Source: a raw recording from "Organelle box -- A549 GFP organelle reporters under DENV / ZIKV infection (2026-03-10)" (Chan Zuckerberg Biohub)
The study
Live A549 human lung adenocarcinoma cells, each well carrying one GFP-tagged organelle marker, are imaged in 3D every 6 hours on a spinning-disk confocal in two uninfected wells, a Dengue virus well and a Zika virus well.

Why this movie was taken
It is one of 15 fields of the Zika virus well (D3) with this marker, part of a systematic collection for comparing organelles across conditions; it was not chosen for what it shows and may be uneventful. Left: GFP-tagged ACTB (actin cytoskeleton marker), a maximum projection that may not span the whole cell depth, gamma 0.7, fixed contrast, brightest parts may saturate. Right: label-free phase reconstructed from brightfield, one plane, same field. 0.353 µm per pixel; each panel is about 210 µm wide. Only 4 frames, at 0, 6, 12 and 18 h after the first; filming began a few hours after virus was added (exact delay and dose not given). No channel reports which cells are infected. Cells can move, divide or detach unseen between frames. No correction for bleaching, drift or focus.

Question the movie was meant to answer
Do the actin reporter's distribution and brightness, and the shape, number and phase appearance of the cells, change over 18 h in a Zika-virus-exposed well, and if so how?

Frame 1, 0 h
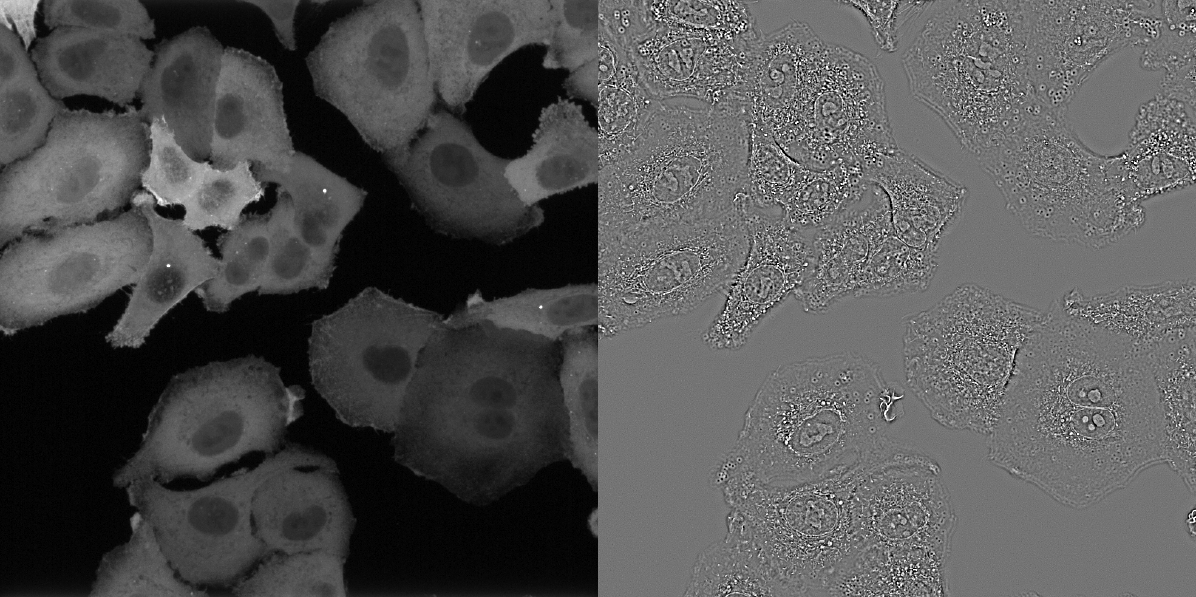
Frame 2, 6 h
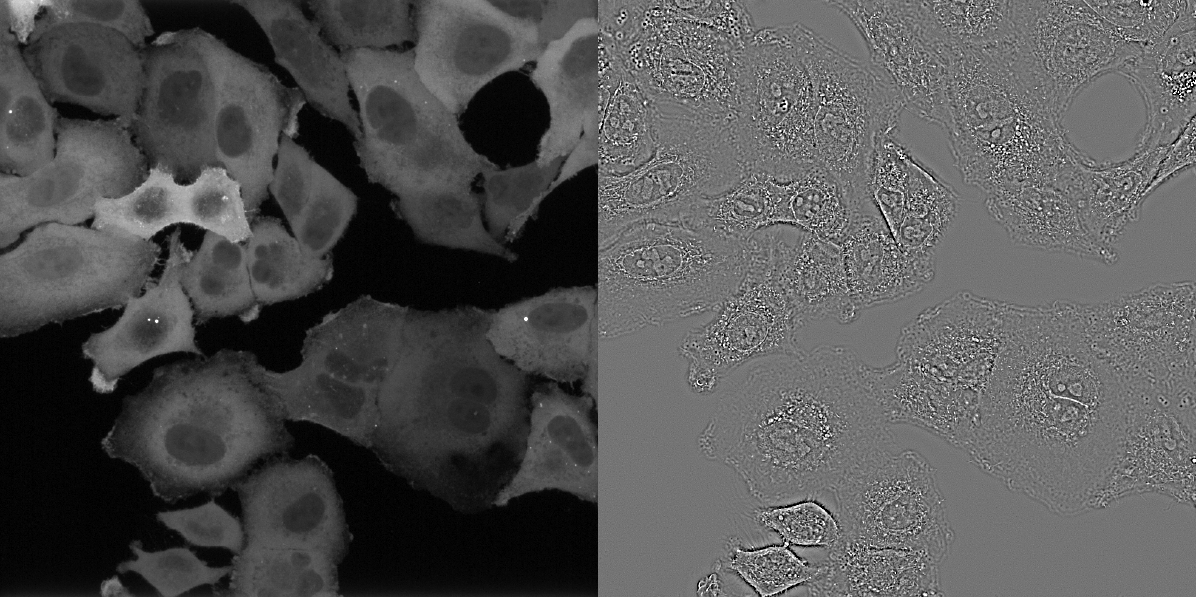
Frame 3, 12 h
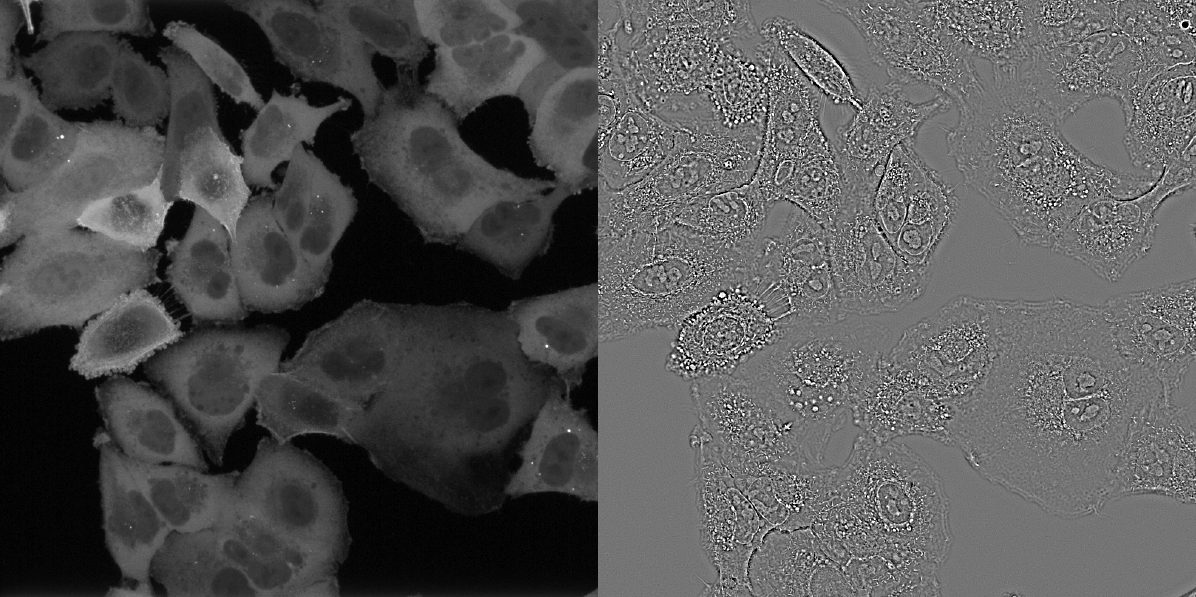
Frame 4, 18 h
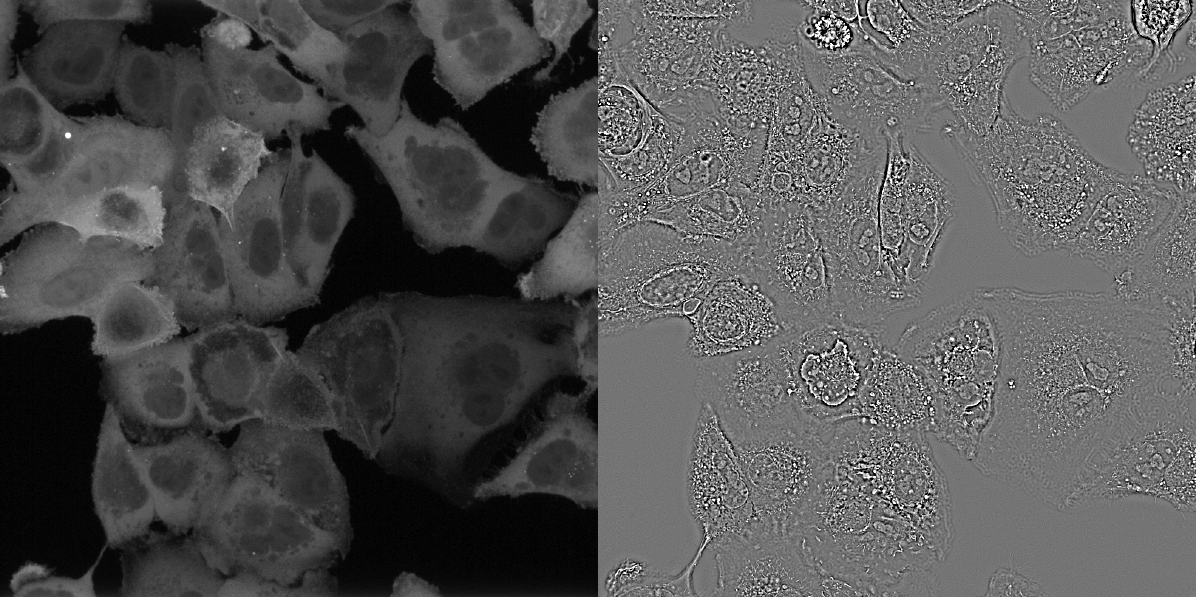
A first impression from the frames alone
Round reporter-free droplets are followed by a scalloped actin-free belt around a nucleus-containing core. At 12 h the cell holds separate round spots without reporter that match phase droplets. At 18 h a scalloped actin-poor belt encircles a granular core with a sharp phase contour. The scalloped outline is what merging round vacuoles would leave. The core keeps cytoplasm-like reporter, so a shell of actin-containing cytoplasm appears to be cut off around the nucleus. This geometry differs from the granular zone of the bay cell, so two kinds of compartment may exist. Entosis (one cell inside another) would also give a ring.

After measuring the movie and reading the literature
Actin-poor belt around a Zika-well cell's core
In one cell of a Zika-exposed well, an actin-poor and probably fluid-filled belt surrounds most of the nuclear region at 18 h; four cells in two other Zika fields show partial or weaker versions, but what the belt is, whether virus caused it, and whether the earlier droplets formed it are untested.

What cannot be tested comes first. There is no membrane marker, infection marker or 3D stack, and 6 h separate the frames. The belt's membrane, its content and its cause are therefore inferred. No blinded or automated count was made.

What is seen is one cell. At 18 h a scalloped belt of 68-75 units surrounds most of a core of 133-139, with a brighter rim outside. It covers about 267 um2 and is not clear at the right, beside a neighbour. The core edge is sharp in phase and the belt smoother. Position matching of seven neighbouring cells makes this probably the droplet cell of 12 h; brightness does not help.

At 12 h, phase-bright spots over the nucleus coincide with dips in GFP. They are dimmer than their surroundings, not empty. A few larger dark GFP spots have almost no phase contrast, so the first reading mixed two kinds of spot.

Two parts of that reading fail or weaken. The core does not hold cytoplasm-like reporter: it matches the cell's earlier nuclear and granular region. And the phase-bright droplets are poor candidates for merging fluid vacuoles, since a vacuolated cell in the Dengue well shows phase-dark, GFP-poor vacuoles. That argument has limits: phase sign may vary with focus, and the large Zika-well compartments are not consistently dark either.

Related forms appear in both other Zika fields opened. ZIKV_13 has two cells with sharp-edged, reporter-poor compartments at 18 h that were absent at 12 h. ZIKV_9 has two cells with weaker belts, where one reading is no lower than the core. I saw none in two uninfected fields or one Dengue field, although one uninfected cell has an unmeasured dark patch at 0 h. Two of two against none of three fields, unblinded and with one Zika well, does not establish a viral cause.

The best explanation is late cytoplasmic vacuolization around the nucleus (about 60%). Retraction of a dying cell's endoplasm (about 22%), cell-in-cell (about 10%) and imaging or overlap (about 8%) remain. Maximum projection would more likely hide a belt than create one, but overlap may brighten its rim.

No paper accompanies the data. Vacuolization under Zika is known; the nearest paper opened describes it in fixed myoblasts, and the key original could not be opened. Only the near-circumferential arrangement in live A549 cells may be new.

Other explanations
1) Retraction or condensation of a dying cell's endoplasm, leaving a thin dim skirt: about 22%. For: total GFP and area fall, sharp core edge. Against: scalloped inner border with a brighter outer rim; closed compartments in ZIKV_13.
2) Entosis or cell-in-cell: about 10%. For: ring geometry; a concentric round core at the left edge of the same field at 18 h resembles it; the ZIKV_9 rings could too. Against: neighbours are accounted for one-to-one among the seven matched cells, no second nucleus visible in the rim, core at the GFP level of the cell's own earlier nuclear region. The reader's refuting test, counting nuclei and membranes within the belt, cannot be run.
3) Projection, focus, overlap or other imaging cause: about 8%. A maximum projection fills dark zones from above and below, so it would tend to hide a belt rather than create one. But it may not span the cell, and overlap can brighten the rim: the left rim lies against the bright left cell and the gap at right is beside a neighbour. The phase is one plane, so its contrast sign can change with focus. Gamma is monotonic and was inverted; the belt and core are far from saturation; neighbours in the same frame stay bright, so bleaching does not explain it.
4) Independently, wrong tracking: about 15%. It would remove the droplet-to-belt sequence, not the belt.
5) Phase-bright droplets fusing: about 15%, a sub-case of the vacuole reading. Against: opposite phase sign to the DENV vacuoles; bright spots in the 18 h core are not reporter-poor (+12.7), so they cannot be followed as the same bodies. This also counts against my earlier idea that the droplets simply persist in the core.

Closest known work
Nearest opened: PMC7508361 (passages), ZIKV-infected human myoblasts with strong vacuolization by electron microscopy at 48 h, read as paraptosis-like. Same: late vacuolization under ZIKV. Differs: fixed cells, another cell type, no actin reporter.
PMC6971992 (passages): review stating that ZIKV causes extensive ER-derived vacuoles and paraptosis-like death, citing Monel et al. 2017.
Monel et al. 2017 (PMC5470047): tried, not available. The true nearest result is probably here; whether it shows a belt around the nucleus is unknown.
PMC9555206, PMC7697661 (passages): vacuoles in ZIKV-infected neural progenitors.
PMC10754076 (passages): flavivirus concentrates ER in perinuclear compartments; may relate to the granular zone, not to a fluid belt.
PMC9431523 (passages): ZIKV-infected A549 cells round from about 24 h post infection; vacuoles not described in the passages read.
PMC11496782 (passages): label-free phase imaging of Vero cells infected with a related virus; no vacuole match in the passages returned.
PMC9267113 (search abstract only): drug-induced vacuolation in A549, no virus.
Left as possibly new: only the near-circumferential arrangement around a nuclear/granular core in live A549 cells with an actin reporter.

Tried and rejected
Tracking to the left neighbour (displacement cost about 2.5 times higher; brightness uninformative). Panel misregistration as cause of the droplet match (minimum 1 px from zero offset). 'Core has cytoplasm-level reporter' (rejected). 'Phase-bright droplets are fluid vacuoles that merge' (disfavoured). 'The droplets persist in the core': bright core spots at 18 h are not GFP-poor. Phase brightness as proof of fluid in the belt (fails). Not done: automated or blinded belt count, measurement of the second reporter-poor cell at about (370,365) in the main field (seen), and opening ZIKV_11.

